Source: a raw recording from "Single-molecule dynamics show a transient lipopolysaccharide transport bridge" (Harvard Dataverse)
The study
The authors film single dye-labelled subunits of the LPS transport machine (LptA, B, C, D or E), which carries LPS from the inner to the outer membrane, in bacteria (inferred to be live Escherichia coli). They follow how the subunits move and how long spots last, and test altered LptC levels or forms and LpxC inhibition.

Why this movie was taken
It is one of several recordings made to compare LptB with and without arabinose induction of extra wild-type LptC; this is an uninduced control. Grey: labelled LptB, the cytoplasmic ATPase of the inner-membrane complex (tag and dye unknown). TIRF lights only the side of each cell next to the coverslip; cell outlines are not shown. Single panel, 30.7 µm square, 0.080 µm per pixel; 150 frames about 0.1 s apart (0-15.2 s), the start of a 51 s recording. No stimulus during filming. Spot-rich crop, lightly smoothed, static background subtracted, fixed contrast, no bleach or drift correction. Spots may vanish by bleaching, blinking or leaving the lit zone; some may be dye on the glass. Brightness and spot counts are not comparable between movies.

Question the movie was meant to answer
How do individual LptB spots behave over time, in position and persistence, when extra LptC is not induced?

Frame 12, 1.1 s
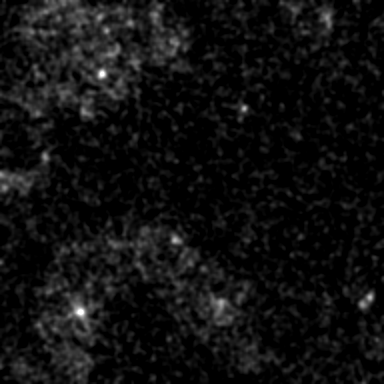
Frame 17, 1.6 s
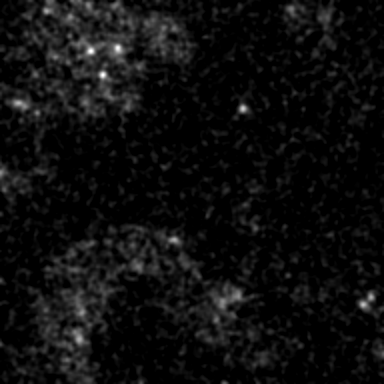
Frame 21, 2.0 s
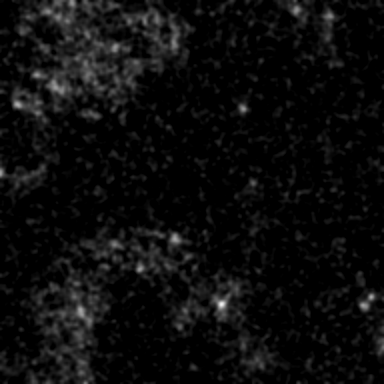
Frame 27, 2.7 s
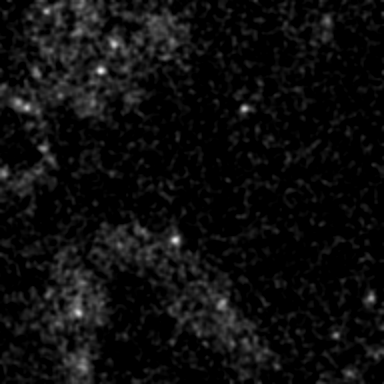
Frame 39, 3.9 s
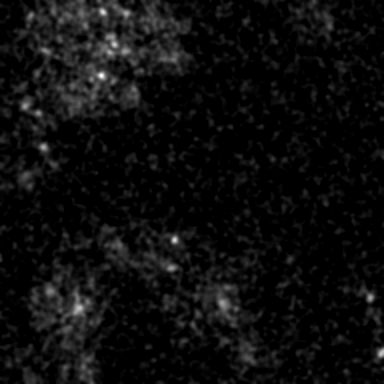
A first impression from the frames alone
One membrane place lights up with LptB in four separate bright phases over about 13 s. LptB is bright at 0.8-1.7, 2.7-6.6, 8.1-10.6 and about 12-13.6 s, each time within about 0.3-0.4 µm of the same place. The dark gaps are roughly 1-1.5 s, and spots elsewhere in the same haze do not share them. LptD-LptE in the outer membrane is expected to be far less mobile than inner-membrane LptB, so one possibility (inference) is an outer-membrane docking place where bridges form again and again. One tethered LptB with a blinking dye, or a complex with two labelled LptB subunits, could look the same. If re-docking is the cause, off times would report bridge re-formation, which no dwell-time count of single spots would show.

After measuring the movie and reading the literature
A confined LptB spot that keeps relighting
One labelled LptB spot goes dark and relights within the same half-micrometre patch of a bacterium over 13 seconds, but it wanders inside the patch, and this recording cannot tell a flickering label or a brief escape from repeated docking.

First, what is missing. Docking would need LptD imaged with LptB, and blinking would need laser-power or fixed-dye controls. Neither exists here, and only 15 of 51 s are available. The cause is therefore untested.

LptB powers lipopolysaccharide export from the inner membrane. The first reader saw one LptB place light four times and suggested repeated docking at the outer membrane. The recurrence is real: four linked tracks in frames 9-135 have mean positions within about 0.23 µm. The tidy four-phase description is not. One to four gaps of at least 0.6 s appear depending on threshold; only the 1.2 s gap is found at all five thresholds and the 0.8 s gap at four of five. The gap near 7 s contains flickering spots.

The place is not a point. The spot wanders with SD 121 x 160 nm, against under 41 nm for two immobile spots. Linked tracks level off near 0.06-0.08 µm², suggesting a patch about 0.4-0.5 µm wide, and positions jump 0.26, 0.58 and 0.28 µm across the gaps. A rigid dock is not supported; a moving partner is not excluded.

Nor is the site unique. In six of six movies, with and without induced LptC, some confined tracks relight nearby within 6-20 frames: 36 of 217 in all. This is a minority behaviour. In the main movie 14 tracks form chains of three or more, against 0.2 expected, but longest chains in other movies mostly do not beat their null, and the ring null is biased low.

Is it the same molecule? Return rate falls from 1.43 to 0.37 per 100 frames with delay, as blinking or brief escape would give. Against this, returns stay above expectation even beyond 4 s, as a lasting patch would give. Immobile tracks relight in 2 of 22 cases, not distinguishable from confined tracks (p = 0.54), so I withdraw my earlier argument that immobile dye blinks too rarely. Brightness is single-spot-like, but clipping prevents counting dyes.

I put one or a few confined complexes seen intermittently at 0.50, successive visitors to a patch at 0.27, re-docking at 0.15, chance 0.05 and artefact 0.03. Smoothing and background subtraction cannot make the recurrence, though thresholding sets the phase count, 100 ms exposure hides fast LptB, and overlapping cells are possible.

The nearest opened paper shows TonB and FepA confined at this scale (PMC5147803); seconds-long fluorophore blinking is also known (PMC7536177). What remains is local relighting of LptB, cause unknown. The source paper could not be opened.

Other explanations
(1) Different LptB molecules visiting one confining patch, or a geometrically favoured strip of a cell, without docking: about 0.27. FOR: excess returns at long delays; neighbouring spots in one line also confined; cell outlines unknown. AGAINST: falling hazard.
(2) Re-docking at a lasting outer-membrane partner: about 0.15. FOR: local returns at all delays. AGAINST: this spot moves 3-4 times more than immobile spots, so an anchor must move; jumps of 0.26-0.58 µm; no LptD channel. UNTESTED directly.
(3) Dye on glass, drift, focus or processing: about 0.03. Motion is uncorrelated with the immobile spot (r -0.06 and 0.11), haze steady. Smoothing, 2x enlargement and a static background cannot create separate phases at one place, but clipping hides intensity steps, the threshold sets the phase count, and 100 ms exposure blurs fast LptB, so loss of a spot need not mean loss of a molecule. TIRF projects about one membrane side; overlapping cells cannot be excluded.
(4) Chance overlap of unrelated tracks: about 0.05. Main movie 14 tracks in chains of 3 or more against 0.2 by density-weighted placement. Not uniformly strong: the longest chain is within the null maximum in 5 of 5 other movies wherever printed (6/5, 5/5, 6/6, 5/5; only the first exceeds it, fifth movie truncated), and the ring null is biased low because the ring can leave the cell.

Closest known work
PMC5147803 (opened, passages), nearest: single TonB and FepA in live E. coli are confined to radii of 0.266 and 0.180 µm. Same: confinement at this scale in the envelope. Differs: not Lpt, repeated relighting not its subject in the passages read. PMC7536177 (opened, passages): single fluorophores including PA-JF549 blink over several seconds and mimic clusters. Same: one molecule lights repeatedly. Differs: other dyes and setting. PMC11458178 (opened, passages): only cites the source paper in what was read. PMC3520911 (not opened, abstract): blinking causes overcounting. PMC10842706 (source, could not be opened). Left as possibly new: only that LptB spots relight locally in confined patches, cause unknown.

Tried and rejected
Withdrawn from my first draft: that immobile dye blinks too rarely to explain the site. The pooled test gives 2 of 22 against 36 of 217, p = 0.54, and the hand-picked off-cell list was small and included spots moving 60-85 nm. Other counter-evidence: the other8 spot at (354,321), SD 40 nm, had seven phases at threshold 42, but at 53 it is near threshold and lies within 6 px of a cell, so it is no clean control. Four clean phases: rejected, threshold-dependent. Static docking point: not supported. Drift and shared focus dip: rejected. Chance: unlikely in the main movie; longest-chain tests elsewhere weak. First Gaussian fit failed on clipped pixels, refitted.

